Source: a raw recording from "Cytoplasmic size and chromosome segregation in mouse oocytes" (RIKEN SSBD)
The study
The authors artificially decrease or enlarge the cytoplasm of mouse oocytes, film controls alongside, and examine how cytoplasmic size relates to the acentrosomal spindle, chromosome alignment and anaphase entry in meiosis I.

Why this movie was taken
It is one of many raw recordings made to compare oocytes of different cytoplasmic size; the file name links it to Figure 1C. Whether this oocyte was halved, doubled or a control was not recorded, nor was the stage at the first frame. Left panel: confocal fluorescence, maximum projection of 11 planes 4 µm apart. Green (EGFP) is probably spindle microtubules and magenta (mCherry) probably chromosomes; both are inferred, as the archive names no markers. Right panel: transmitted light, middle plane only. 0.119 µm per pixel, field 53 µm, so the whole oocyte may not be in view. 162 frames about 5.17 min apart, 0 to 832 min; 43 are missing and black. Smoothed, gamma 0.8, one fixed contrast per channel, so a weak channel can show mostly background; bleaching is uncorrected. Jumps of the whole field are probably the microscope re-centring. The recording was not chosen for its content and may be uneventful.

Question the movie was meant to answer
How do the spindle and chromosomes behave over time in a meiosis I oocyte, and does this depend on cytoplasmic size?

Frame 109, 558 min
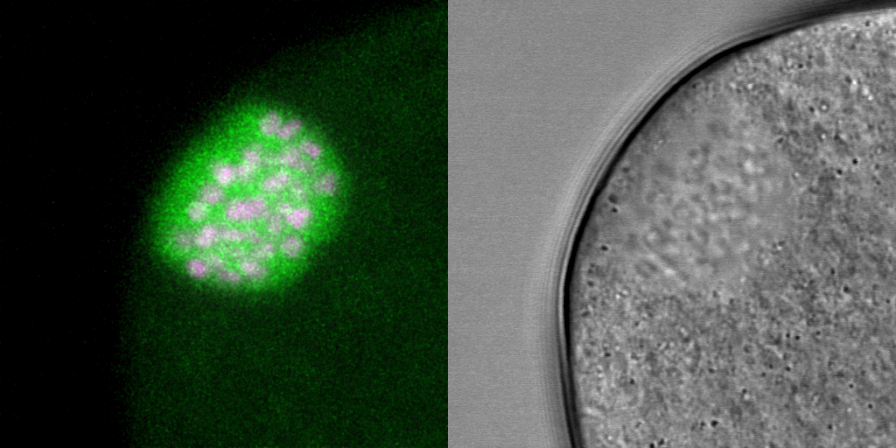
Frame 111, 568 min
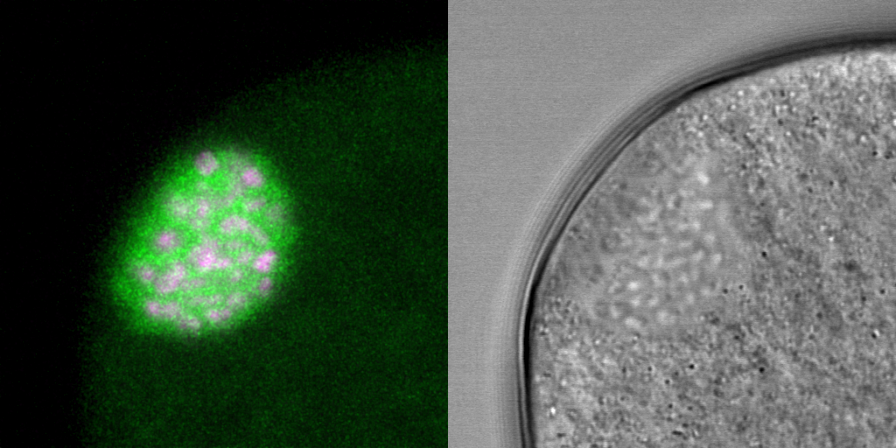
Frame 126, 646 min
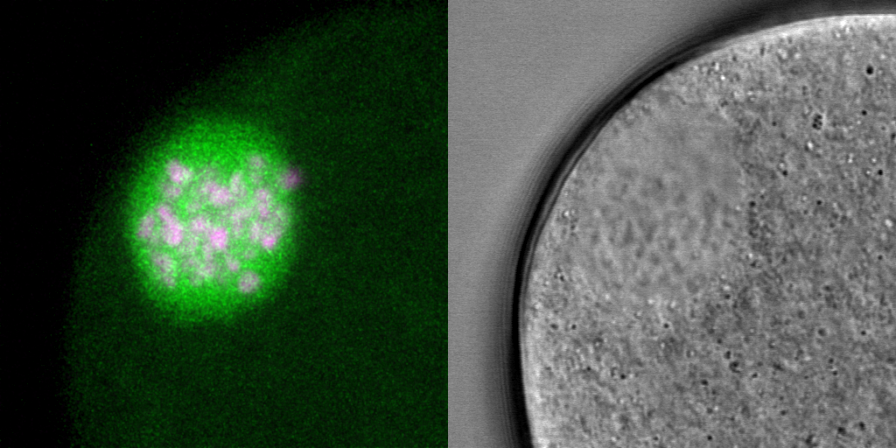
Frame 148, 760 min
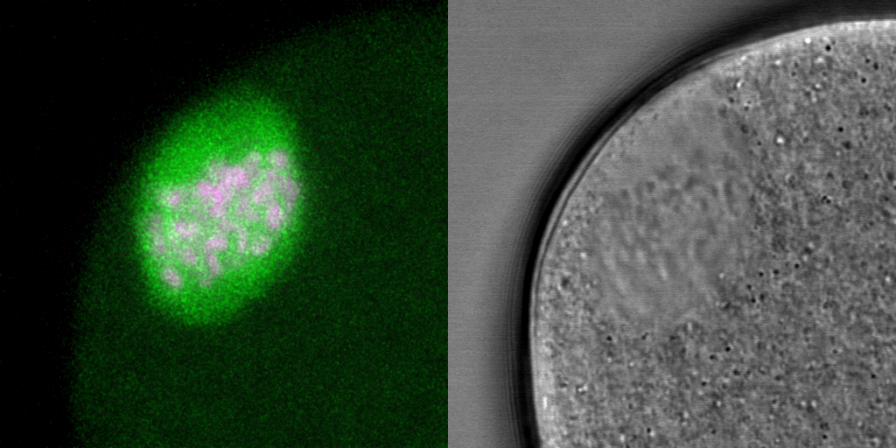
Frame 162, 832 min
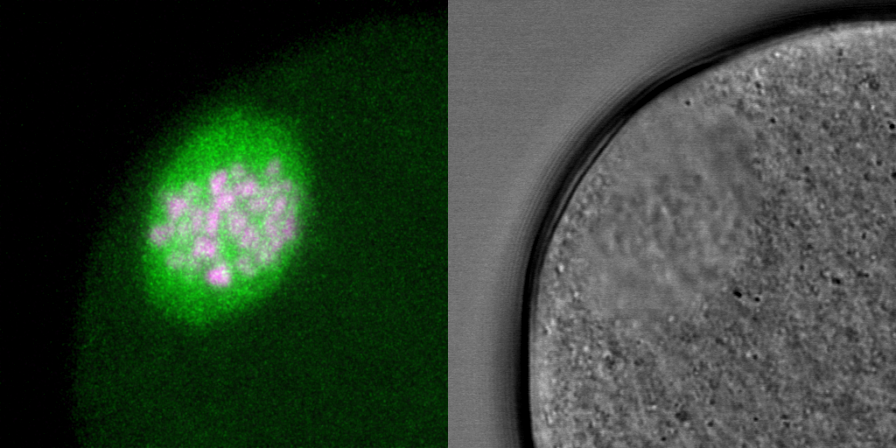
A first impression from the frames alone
Late bivalents look round although the spindle again appears close to side-on, suggesting lost stretch during the long arrest. Seen: at 331-357 min many bodies are slender rods along the spindle axis. By 661-832 min the microtubule outline is again about 26-29 µm long with chromosome-free polar regions on both sides, yet the bodies in the fluorescence are mostly compact and round; only faint streaks return in transmitted light. Established: a bioriented bivalent under tension should look elongated in side view. Inference: if the spindle really is side-on, tension fell after hours of arrest, through weaker kinetochore fibres, loss of biorientation or further compaction. This is not explained by the notes' account of simple tilting away and back. Residual tilt and 4 µm planes are the main alternatives.

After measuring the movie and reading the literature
Late chromosomes look rounder; tilt may explain it
In one egg cell stalled before division, the paired chromosomes look rounder in flattened images after about 11 hours, but viewing the division machinery at an angle can produce this, so a loss of pulling force is neither shown nor ruled out.

The test that would settle this, the 3D spindle axis and 3D bivalent length, cannot be run: the movie holds only a maximum projection of planes 4 µm apart, and this projection could by itself have produced the effect.

What is seen, in one oocyte: after about 660 min the bivalents look shorter. Projected length is below 2.6 µm in 18 of 21 late frames and 0 of 16 early ones, at unchanged width, and noise or blur does not reproduce it. 

The first reader's inference needs the spindle to be side-on again. That is not supported. In the clear side view (frames 69-77) the plate is 7.7 µm thick and outline, plate normal and rods agree within 2-4°. Late, the plate is about 13 µm thick and the outline's long axis lies 43-48° from the plate normal, so a 26-29 µm outline does not certify a side view. Transmitted-light streaks, at cytoplasm level in frames 87-128, return to 0.30-0.32. 

Against my reading: at similar plate aspect, frames 57-68 have longer bodies (2.95 vs 2.32 µm) and stronger streaks (0.50 vs about 0.31) than late frames. The plate normal also misleads at times: in frames 87-95 and in L3 frames 76-86 the rods follow the outline instead. 

A simulation shows why this stays open. A round plate of 4.2 µm rods cannot give the late values, but an oval plate of the same rods tilted 60°, or 3.2 µm rods in a round plate tilted 30-45°, comes close. The clear early side view lies between those rod lengths, so little or no shortening is required, yet some is allowed. The spindle also narrows from 21.1 to 18.8 µm, which could accompany weaker stretch. Weaker fibres, lost biorientation and compaction are all untested.

Context: the oocyte starts with two germinal vesicles and shows about 40 bodies against about 20 in two other movies, so crowding is severe and any conclusion applies to this cell only. None of three other movies is a comparable arrest; in one (L3) bodies also look shorter just before the chromosomes separate.

The source abstract does not mention this; its full text was not available. The nearest paper opened ties under-elongated spindles to unstretched bivalents (PMC12457643). Slow loss of stretch in arrest would be what is left as new, and it is not shown here. Verdict: the appearance is real; oblique viewing and crowding are the likelier cause (about 55%), true partial shortening about 30%.

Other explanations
1. Real partial loss of bivalent stretch in arrest, alone or with tilt: about 30%. For: 20-25% shorter projected length and weaker streaks at similar plate aspect; gradual decline; spindle width, little affected by tilt if axisymmetric, falls 21.1 to 18.8 µm, so a smaller spindle could pull less. Against: plate aspect is not a sound tilt gauge (early plates thick from unaligned bivalents; later plate possibly oval); tilt alone can fit. Mechanism (k-fibres, biorientation, compaction) is wholly untested.
2. Bodies splayed rather than shortened: about 5%. For: S falls. Against: length also falls.
3. Further compaction, or univalents: about 5%. Against: width unchanged; counts 27-40 late, no rise towards 80, though projection merges bodies.
4. Noise, bleaching, blur: about 5%. Against: degradation test; chromosome intensity 123 late vs 110-144 early.

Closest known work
Nearest opened: PMC12457643 (passages read). Kif11-haploinsufficient mouse oocytes have under-elongated spindles, unstretched outer bivalents and delayed or blocked anaphase. Same: spindle shape, stretch and arrest linked, same type of markers. Differs: genetic, measured in 3D, stretch not gained rather than lost. What would be left as new: slow loss of existing stretch during arrest, not demonstrated here.
PMC5665484 (passages read): monastrol shortens bivalents; an etoposide checkpoint arrest does not change stretch or k-fibres. Differs: drugs, no loss over hours in the passages read.
PMC3898714 (passages read): checkpoint arrest with univalents or chromatids. Differs: cohesion lost.
PMC7253481 (passages read): same group, spindle bipolarization; no match in passages read.
PMC10598138 (abstract in search only): TUBB8 expression, stretched bivalents under less tension.

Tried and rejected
Outline long axis as reference: departs from the plate normal by over 40° late. My earlier statement that transmitted-light order is equal early and late at matched aspect (0.27 vs 0.31) is withdrawn: it pooled frames 57-95, and against 57-68 alone order is lower late. My earlier claim that tilt alone cannot fit the plate aspect is also narrowed: it holds for a round plate with 4.2 µm rods but not for an oval plate. Autocorrelation length merges neighbours in dense plates (frame 74, L25). Noise and blur do not explain the drop. Univalent count: no rise.

